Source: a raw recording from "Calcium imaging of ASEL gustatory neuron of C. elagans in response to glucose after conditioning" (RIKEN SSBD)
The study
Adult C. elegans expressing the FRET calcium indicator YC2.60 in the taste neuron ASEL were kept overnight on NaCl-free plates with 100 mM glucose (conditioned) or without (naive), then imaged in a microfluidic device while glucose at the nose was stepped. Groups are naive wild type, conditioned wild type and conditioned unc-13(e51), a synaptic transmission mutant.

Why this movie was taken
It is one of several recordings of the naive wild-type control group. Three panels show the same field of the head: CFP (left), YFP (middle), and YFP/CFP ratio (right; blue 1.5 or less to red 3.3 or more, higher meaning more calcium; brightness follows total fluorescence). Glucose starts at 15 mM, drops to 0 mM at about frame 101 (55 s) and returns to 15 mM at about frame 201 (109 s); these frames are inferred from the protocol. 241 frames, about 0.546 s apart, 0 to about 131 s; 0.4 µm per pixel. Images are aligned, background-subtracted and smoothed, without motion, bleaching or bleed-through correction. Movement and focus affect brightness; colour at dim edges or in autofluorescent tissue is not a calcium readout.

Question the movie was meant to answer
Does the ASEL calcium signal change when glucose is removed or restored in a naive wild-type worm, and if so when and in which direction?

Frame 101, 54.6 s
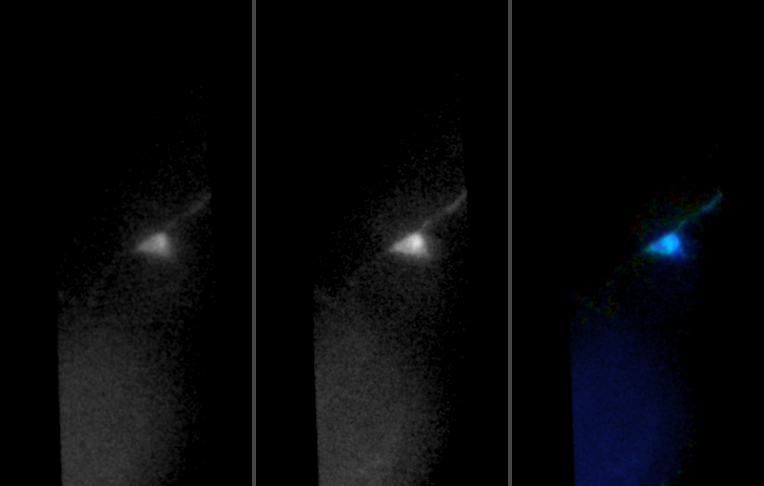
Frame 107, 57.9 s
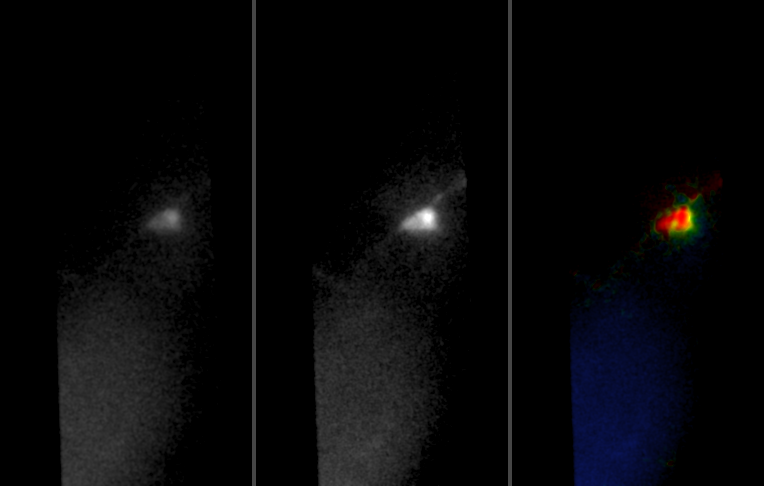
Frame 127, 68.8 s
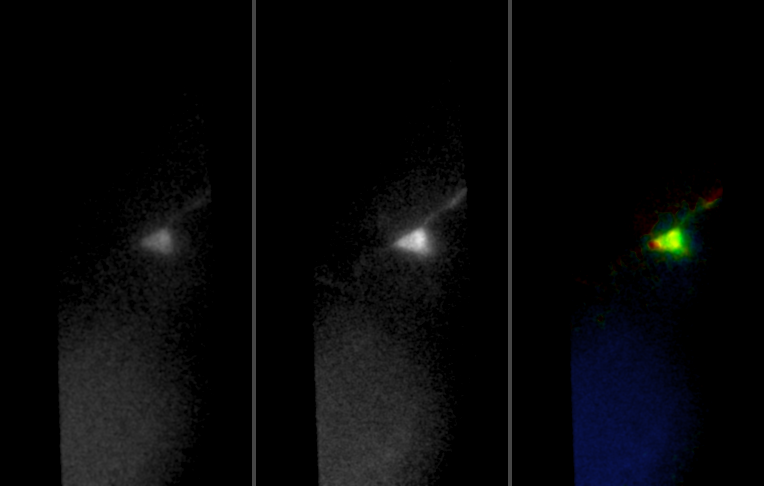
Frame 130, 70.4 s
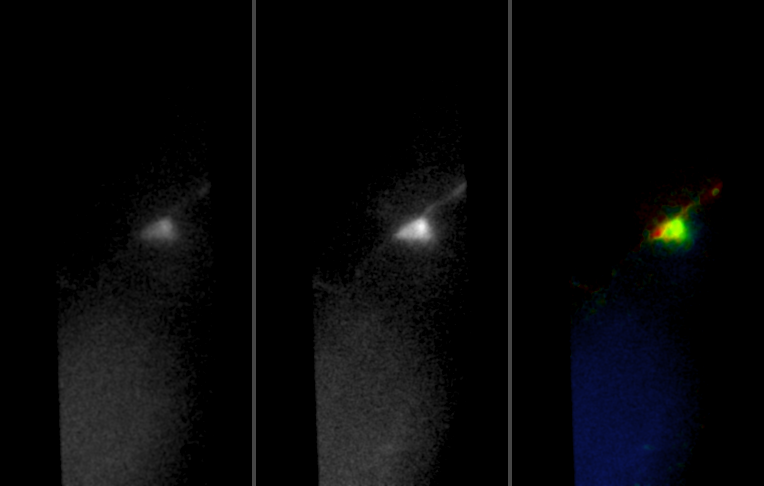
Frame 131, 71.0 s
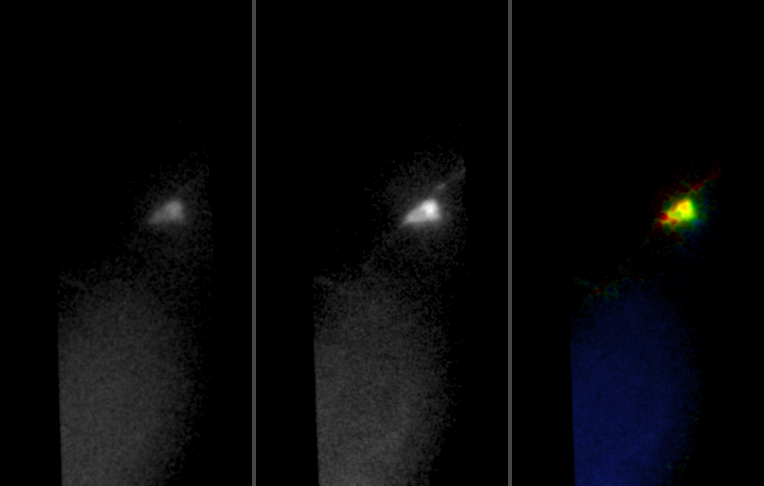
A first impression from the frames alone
ASEL, known for responding to NaCl increases, is strongly excited at the scheduled decrease of glucose. Seen: after a quiet baseline (ratio about 1.7 to 1.9 for roughly 25 s), the ratio rises within one frame of the inferred removal. It reaches about 3.2 by 57.9 s and stays near the display limit to about 65.5 s. CFP dims while YFP brightens, so FRET really rises. Established: ASEL is excited by NaCl up-steps. Inference: an OFF-type response to a sugar has the opposite sign and could mean a separate transduction route, relief from inhibition by glucose, or input from other cells. A slight ionic or osmotic difference between the two solutions could also act as a hidden up-step. The earlier notes report the same timing in three other naive worms, which makes chance unlikely.

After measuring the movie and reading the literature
Salt-sensing neuron activates when glucose is removed
In 5 of 6 worms examined (4 of 4 untrained), calcium in the left salt-tasting neuron jumped within about two seconds of the scheduled removal of glucose, which is the result the original paper already reports; these movies do not test why.

What these movies cannot test comes first. There is no mock switch, no separate osmolarity check and no receptor or peptide mutant, so the cause and mechanism of the response are untested here.

What is seen is clear. In this naive worm the ASEL ratio is 1.80 (SD 0.04) over frames 61-100, jumps at frame 102 and reaches 3.1-3.3 by frames 106-109. That jump is the largest in the movie. CFP dims as YFP brightens, the process beside the soma rises and body tissue stays flat. The panels are smoothed, background-subtracted and gamma-coded images, so I tested whether processing could create the rise. Changing the mask, dropping saturated pixels and shifting background changed its size but never removed it. Whether single-plane focus contributes is addressed by the opposite channel changes. The whole movie was used, not an excerpt.

The step at the switch exceeds every pre-switch step in 5 of 6 worms: all four naive worms and the one unc-13 worm opened. Summed over the four naive worms it is 3.85, against at most 1.16 in 20,000 pre-switch draws. Several measurements go the other way. Conditioned WT_12 was already rising and fails the step test. Naive_10 passes narrowly and had a larger spontaneous transient before the switch. Naive_3 drifted upward just beforehand. In naive_4 the baseline was quiet only in its second half. Its ratio had mostly declined before glucose returned, and a bump at frame 201 leaves no distinct downward step there, only a steeper decline afterwards.

The best explanation is an OFF-type response of ASEL to glucose. The source paper, PMC10503759, found by search, reports exactly this: ASEL but not ASER responds to a glucose decrease, stays high, and drops on return, and unc-13 mutants respond equally. Its imaging buffer was adjusted to 350 mOsm with glycerol, which argues against an osmotic step without documenting the 0 mM solution separately. It cites little or no Na+ response of ASEL in worms grown without NaCl, which argues against a hidden ionic step. The unc-13 result argues against fast synaptic input; the authors concede that unc-13-independent communication could modulate the response.

The contrast that interested the first reader, salt-ON but glucose-OFF in one neuron, is also published in that Discussion and the Fig 7 caption; PMC6333676 restates the salt rule. The observation is therefore confirmed and ordinary for this dataset. Only the mechanism is open, and these movies cannot decide it.

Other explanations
1. Flow or pressure transient at the valve switch, about 0.05. Needs a mock switch, unavailable. Against it: the elevation lasts tens of seconds. The decline steepens after frame 201 in 5 of 6 worms, but weakly as evidence in naive_4.
2. Hidden osmotic step, about 0.05. Buffer was adjusted to 350 mOsm with glycerol; separate matching of the 0 mM solution is not spelled out.
3. Hidden ionic up-step, about 0.03. Same stated base buffer, no ASER response, and ASEL reportedly shows little or no Na+ response in NaCl-free-grown worms.
4. Input from other cells. Fast synaptic input <0.05: 1 of 1 unc-13 worms opened responds (2.07 to 3.79) and the paper reports an equal response in 12. Peptide or gap-junction input about 0.1, overlapping with the main reading.
5. Motion, focus, bleaching or processing artefact <0.02: opposite channels, flat body tissue, a near-motionless replicate, robust to mask and background.
6. Chance spontaneous activity: <0.01 for the four naive worms together, but not negligible for naive_10 or WT_12 alone.

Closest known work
PMC10503759 (opened): the nearest paper and the source. Same finding, sign, sustained course, ASER control and unc-13 result; it reports group averages. What is left as new here: nothing beyond single-worm detail.
PMC6333676 (opened): states that ASEL is activated by NaCl increases and ASER by decreases (citing Suzuki et al. 2008); glycerol-matched 350 mOsm buffers. Opposite stimulus sign; no glucose in the passages read.
PMC6401061 (abstract only): NaCl evokes all-or-none depolarization in ASEL; different stimulus.

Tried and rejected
Motion, duplicate frames, saturation and tissue-wide colour shift rejected as causes. Mask threshold, fixed disc, unsaturated pixels and background offsets (+0.02, +0.05, -0.02 in linear units) do not remove the rise. First random-time test standardised by whole-movie SD (8.99 against maximum 5.87) was replaced by a pre-switch-only null (3.85 against 1.16). My first draft read the fall after glucose return as a clear event in naive_4; the step test does not support that. The frame-201 bump has no equal in the other five movies. The process mask is crude and supporting only. Searches for an earlier sugar-OFF response in ASE found only the source paper.

